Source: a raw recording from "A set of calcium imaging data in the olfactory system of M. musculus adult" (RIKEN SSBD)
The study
In vivo two-photon GCaMP imaging in adult mice, from sensory neurons in the nose to mitral/tufted cells in the olfactory bulb, comparing activity during nasal airflow and during odors at several dilutions.

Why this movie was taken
It is the blank (no odor, inferred from the file name) of a concentration series whose other trials use amyl acetate or ethyl hexanoate. The mouse is tracheotomized and sniffs artificially, one cycle per 0.6 s (inferred). GCaMP3 reports calcium in mitral/tufted cells, probably their dendrites in glomeruli (inferred). Both panels show the same 501 x 24 µm strip, 0.66 µm per pixel. Top: fluorescence, lightly smoothed. Bottom: dF/F against the mean of 48-53 s, blurred by 4 µm (black no change; red +30%, yellow +80%, white +150% or more; blue -25%, cyan -50%). There are 198 frames, 0.111 s apart, each the mean of 3 scans, covering 48.0 to 69.8 s of a 73 s recording. Stimulus times are not recorded; odor onset in the odor trials is inferred at about 55 s. No motion or bleaching correction, so shifts of the narrow strip can look like signal changes. Any activity steady through the baseline is subtracted from the bottom panel.

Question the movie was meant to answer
What does mitral/tufted cell calcium do during artificial sniffing when no odor is given, for comparison with the odor trials?

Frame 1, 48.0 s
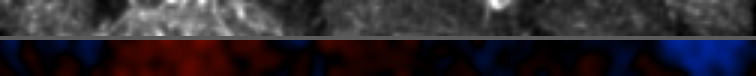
Mitral and tufted cells carry the olfactory bulb's output. Each mitral cell, and most tufted cells, sends its apical dendrite into one glomerulus, where it meets sensory axons that all carry the same odorant receptor (PMC2727791). Airflow alone can drive this circuit: in other work, olfactory sensory neurons respond to mechanical pressure as well as odorants, and mitral/tufted cells often fire in step with sniffing (PMC7378796). Periglomerular and short-axon cells then shape that drive by inhibition. This blank trial asks what GCaMP3 calcium does when the artificial sniff pulls air through the nose without added odor.

The strip crosses several patches of fine, tangled neuropil separated by darker gaps, probably about five glomeruli cut through their dendritic tufts. A compact bright body in one gap may be a juxtaglomerular tufted cell soma.

The glomeruli are not in the same state. Calcium in the brightest tuft is about 7% above its own 48-53 s mean, the tuft at the far end is about 11% below its mean, and the middle and near-end tufts sit close to theirs. The detector offset is still in the signal, so the true fractional changes are somewhat larger. Resting calcium therefore probably fluctuates separately in each glomerulus, perhaps at different sniff phases, though one frame cannot exclude tissue movement or establish a rhythm.

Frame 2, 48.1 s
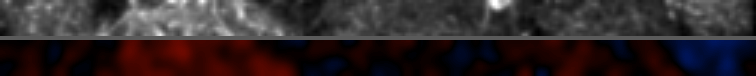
The far-end glomerulus is climbing back toward its own mean: its deficit shrinks from about 11% to 6% within 0.11 s, about a fifth of a sniff cycle. The recovery spans most of the tuft while its dendrites and the bright soma nearby stay in place, which favors calcium entry over sideways movement, though a small focus shift remains possible. Probably a new volley from the sensory axons, or release from periglomerular inhibition, is depolarizing many dendrites together; GCaMP3 can begin to rise this fast, with a half-rise of about 35 ms in vitro (PMC4630588).

The brightest tuft does not share the change. It stays about 8% above its mean, so a gain common to the whole strip cannot explain the recovery. The middle glomerulus stays within about 2% of its mean. Separate timing between glomeruli gains some support; whether it follows the sniff needs several cycles.

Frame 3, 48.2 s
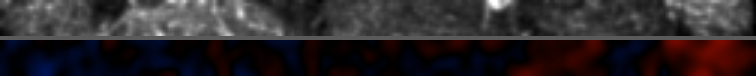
The two glomeruli have now swapped states. Calcium in the brightest tuft falls from about 8% above to its own mean, while the far-end tuft overshoots its mean by about 10%. The tuft between the bright soma and the far end is only weakly and patchily raised, by about 2%, and the near-end glomerulus slips slightly below its mean. The dendrites hold their places throughout, so sideways drift is an unlikely cause.

The far-end tuft has climbed through three successive frames, which fits sustained excitation of its mitral/tufted dendrites, probably by a sensory volley. The fall in the brightest tuft suggests that calcium entry stopped and extrusion took over, perhaps helped by periglomerular inhibition. GCaMP3 can follow part of such a fall, since it decays over about 0.2 s in beating heart cells (PMC4630588), but a slight tilt of the tissue through focus could also lower one end and raise the other.

The far-end tuft may simply lag the brightest one within the sniff, which needs repetition.

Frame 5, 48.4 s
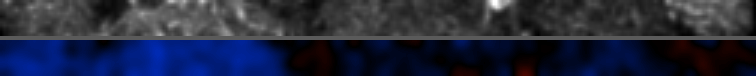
The glomeruli are now losing calcium in sequence. The near-end and brightest tufts drop first, to about 7-9% below their means by 48.3 s, and further to about 11-13% below by 48.4 s. The far-end tuft holds its roughly 10% rise until 48.3 s, then falls back nearly to its mean. The tuft beside it has lost its weak rise. Probably the sensory drive is ending earlier in one pair of glomeruli than in the far one, so their mitral/tufted dendrites extrude calcium at different times, perhaps with feedforward or periglomerular inhibition helping.

The decline stops sharply at the brightest tuft's border, its dendrites stay in place, and the middle tuft and the sharp-edged soma next to it change by only 2-3%. A smooth tilt of the tissue would give a gradient across the strip, so that explanation weakens, though a local focus shift could still deepen the fall.

The far-end tuft appears to lag by roughly 0.1-0.2 s, still seen in only one cycle.

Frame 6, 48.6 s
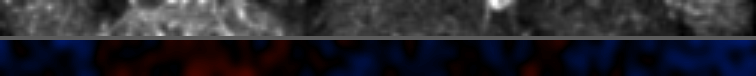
The mitral/tufted dendrites of the brightest glomerulus are excited again. Their calcium jumps from about 13% below the mean to 2% above it in one 0.11 s step. The near-end tuft recovers only partly, to about 3% below, while the far-end tuft slips to about 5% below its mean. The brightest tuft was raised and the far-end tuft low at 48.0 s too, so a similar pattern is returning after about 0.55 s, close to the inferred 0.6 s sniff.

This is the first hint of a rhythm. Probably each pull of air mechanically excites the sensory axons of this glomerulus, and the volley opens calcium channels across its tuft, with the far glomerulus following later. The rise fills the tuft, stops near its border, and brightens dendrites that stay in place, which argues against sideways drift. The mouse breathes separately through its trachea, however, so rhythmic focus shifts remain possible, and one recurrence cannot prove locking to airflow.

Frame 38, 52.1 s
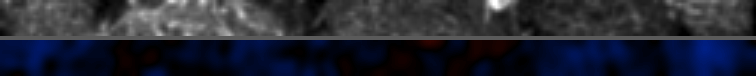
The mitral/tufted dendrites keep cycling without added odor, peaking once every 0.60 s, and their average calcium shows no clear lasting change. Over the latest cycle, calcium in the brightest tuft rises to about 12% above its mean, falls to about 11% below it some 0.3 s later, and is recovering by 52.1 s. The near-end tuft follows closely at about two-thirds of the size. The far-end tuft peaks about 0.2 s later, at only about 4% above its mean, and is now about 9% below it; its peaks are uneven, the largest reaching about 16% at 50.1 s.

Probably each artificial sniff drives sensory axons of different receptor types with different strengths and delays, and local inhibition shapes each tuft's output. The middle glomerulus barely cycles, by 1-2%, as if airflow drives it weakly. It and the sharp-edged soma, where movement should show most, stay nearly steady, which argues against tissue movement as the main cause.

The tuft beside the far end rises with the brightest tuft and falls only slightly later, so it does not share the far-end delay.

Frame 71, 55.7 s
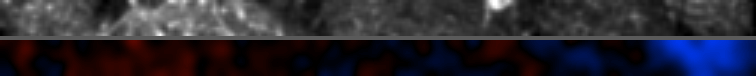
The mitral/tufted dendrites keep their sniff-paced cycle through the time when odor would be expected, and no glomerulus shows an odor-like calcium surge. In the companion odor trials the middle tuft begins to surge at 55.0-55.1 s, rising by 80% or more, whereas here it stays within about 2% of its mean. In the near-end and brightest tufts, calcium peaks about 8% above the mean at 55.3 s, falls to about 7% and 11% below it by 55.6 s and rebounds by 55.7 s, so their drive persists with airflow alone.

The far-end glomerulus differs. It ran low once before, at about 52.6-53.6 s, reaching about 17% below its mean, then cycled normally with a peak of about 12% at 54.9 s. From 55.1 s it stays below its mean, about 8% low at 55.3 s and 18% at 55.7 s, and its delayed peak shrinks to a shoulder. Probably its sensory drive has weakened, or inhibition from other glomeruli is holding it down. Its dendrites keep their positions, but a local focus shift could also lower it, and one cycle cannot show that the change lasts. A blank valve switch might alter airflow, but its timing is unknown.

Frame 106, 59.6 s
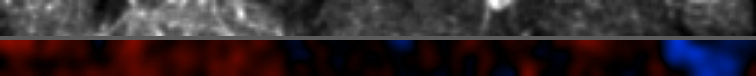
Sniff-driven calcium strengthens in the near-end and brightest glomeruli while the far-end glomerulus stays suppressed. Peaks in the brightest tuft climb from about 8% above the mean at 55.3 s to 18% at 58.3 s, and the near-end peaks from 8% to 15% at 57.8 s. In the cycle shown the brightest tuft rises from about 7% below its mean at 59.2 s to 15% above at 59.5 s, and is already declining at 59.6 s. It is mostly the average level that rises, while the swing within each sniff grows little, so airflow-driven input shows no adaptation and tonic drive or release from inhibition has probably been added. The middle tuft still barely follows, and no tuft shows an odor-like surge.

The far-end glomerulus has stayed low since about 55.2 s, averaging about 13% below its mean, so its deficit outlasts many cycles. It still modulates on that lower baseline: the deficit is deepest, about 20%, at 59.3 s and eases to 11% by 59.6 s, as the brightest tuft starts to fall.

The deficit fills the tuft, is deepest along its gap-side margin and stops at its border, and the same dendrites remain visible in place while other tufts change the opposite way. That favors weakened drive or lateral inhibition over a shift of the whole strip, though a local focus change is not excluded.

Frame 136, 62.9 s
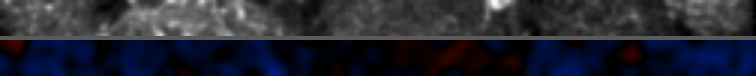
The far-end glomerulus has come out of its long low state. Its calcium climbs from about 17% below the mean at 61.9 s to the mean at 62.1 s, and its delayed excitation returns: about 9% below at 62.4 s, 8% above at 62.8 s, then below again by 62.9 s. Bleaching would not reverse, and a recovery within two frames is too abrupt for slow drift. Probably its sensory drive has returned or an inhibitory input has been lifted. A reversible local focus change remains possible.

The opposite change comes at almost the same time in the brightest tuft. Its peaks are still about 15% above the mean at 61.3 s but only 5-6% at 61.9 and 62.5 s, and it sinks to about 15% below at 62.8 s before rebounding. The near-end peaks weaken too, barely above the mean at 62.5 s. In the companion amyl acetate trials the far-end response also ends at about 61-62 s, so this may be the end of a common stimulus period, though no valve record shows it.

Airflow-paced output persists without an odor-like surge, and the far end still peaks about 0.2 s after the brightest tuft. The middle tuft still barely follows.

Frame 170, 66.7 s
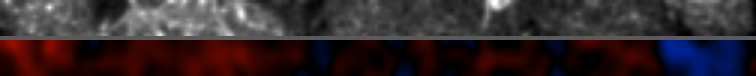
The airflow-paced cycle persists in the mitral/tufted dendrites, about 11 s past the inferred odor time, with no odor-like surge or lasting rise. The brightest tuft now cycles around a level about 4% below its baseline mean, with peaks of only 4-7%. Its calcium falls from about 7% above at 66.1 s to 12% below by 66.4 s, stays low at 66.5 s, then jumps to about 4% above within 0.11 s. A rise faster than the fall fits a synchronized sensory volley opening calcium channels, followed by slower extrusion.

The near-end tuft is still slightly raised at 66.3 s, when the brightest has dropped below its mean, and its trough is shallower, about 4% below. The two therefore do not always follow each other closely, probably because their inputs or local inhibition differ.

The far-end tuft keeps its delayed rhythm but with peaks mostly near its mean, as near 66.3 s, before it sinks about 12% below as the brightest recovers. Its strong peak at 62.7 s was thus not followed by others of that size, so its recovery from the low state is only partial. The middle tuft still barely follows.

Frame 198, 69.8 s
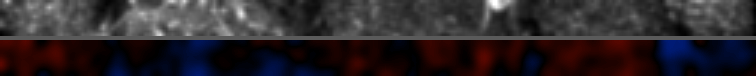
The mitral/tufted dendrites end the trial still cycling with airflow, nearly 15 s past the inferred odor time and with no odor-like surge or lasting rise. The brightest tuft sinks to about 14% below its mean at 69.4-69.5 s, climbs to about 4% above by 69.7 s, and is slightly below its mean at 69.8 s. The near-end tuft has a shallower trough, about 7% below, and stays raised, so its drive probably lasts longer or meets less inhibition. The far-end tuft peaks about 5% above its mean at 69.3 s, while the brightest is already falling, sits about 5-6% below from 69.5 to 69.7 s as the brightest recovers, and is easing back at 69.8 s, so its delay of about 0.2 s persists. The tuft beside it follows weakly and without that delay, the middle one barely.

Across the interval the far-end peaks vary from just above the mean to about 8%, while the brightest tuft's remain at 4-7%. The rhythm has therefore kept its timing through the trial although its level has changed separately in each glomerulus.

Airflow probably gives each glomerulus its own rhythmic baseline, so odor responses should be compared at matching sniff phases.

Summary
Mitral and tufted dendrites receive sensory axons carrying one odorant receptor per glomerulus. In other work, airflow alone excites these axons (PMC7378796), and periglomerular and short-axon cells shape the output. Here, calcium in several tufts rose and fell every 0.60 s throughout the trial without added odor. The brightest and near-end tufts cycled together, by about ±11% and ±8%; the tuft beside the far end followed weakly, and the far-end tuft lagged by about 0.2 s. The middle tuft barely followed.

Two slower changes ride on this rhythm. The far-end tuft cycled around its mean at first, with peaks of about 16% at 50.1 s and 12% at 54.9 s. From about 55.2 to 61.9 s it stayed low, averaging about 13% below the mean, then recovered within two frames with mostly weaker peaks. Over nearly the same period the brightest and near-end tufts rose: their peaks grew from about 8% at 55.3 s to 18% and 15% at 57.8-58.3 s. The brightest tuft's peaks fell back to about 5% by 62 s.

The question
The movie answers largely. Without added odor, mitral/tufted calcium fluctuates at the sniff period with glomerulus-specific strength and delay, and nothing resembles an odor response. In the companion odor trials the middle tuft begins rising at 55.0-55.1 s and gains 80% or more; in the blank it stays within a few percent. The same rhythm and the same 0.2 s lag appear before odor in all four companion trials examined.

The blank is not a flat reference, however. The far-end suppression and the gain elsewhere, within about ±20%, fill roughly the period of the odor responses, which start at about 55 s and, in the far-end tuft with amyl acetate, end at 61-62 s. A response to valve switching is therefore plausible. It is unproven, because stimulus times are missing and a shorter low run occurs at 52.6-53.6 s. No airflow trace proves sniff locking.

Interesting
1. The far-end low state may reflect a pressure change at valve switching, weakened sensory drive, or inhibition from other glomeruli, including the strengthened ones here. In other work some lateral-bulb glomeruli change activity with external air pressure (PMC6768483). Trace amyl acetate is less likely, since that odor raised this tuft and strongly drove the middle one. Confidence: moderate to high that the episode is real, as the deficit stops at the tuft's border and its dendrites stay in place; low on its cause. Test: repeat blanks with valve and flow records, a calcium-insensitive marker and GABA receptor block.

2. The far-end lag could reflect receptor-specific mechanical sensitivity or local inhibition. Tissue movement is an unlikely main cause: dendrites shift by well under a micrometer, the bright soma barely cycles, and after odor the far-end rhythm nearly disappears while the brightest tuft keeps cycling. Confidence: high for the lag, low for the mechanism. Test: vary flow and sniff rate while imaging axons and dendrites together.

3. Neighboring tufts can hold opposite states: near 58.9 s the tuft beside the far end is about 5% above its mean while the far end is 18% below, across their shared gap. This suggests separate drive. Confidence: moderate. Test: sniff-triggered averages over many trials, with motion correction.

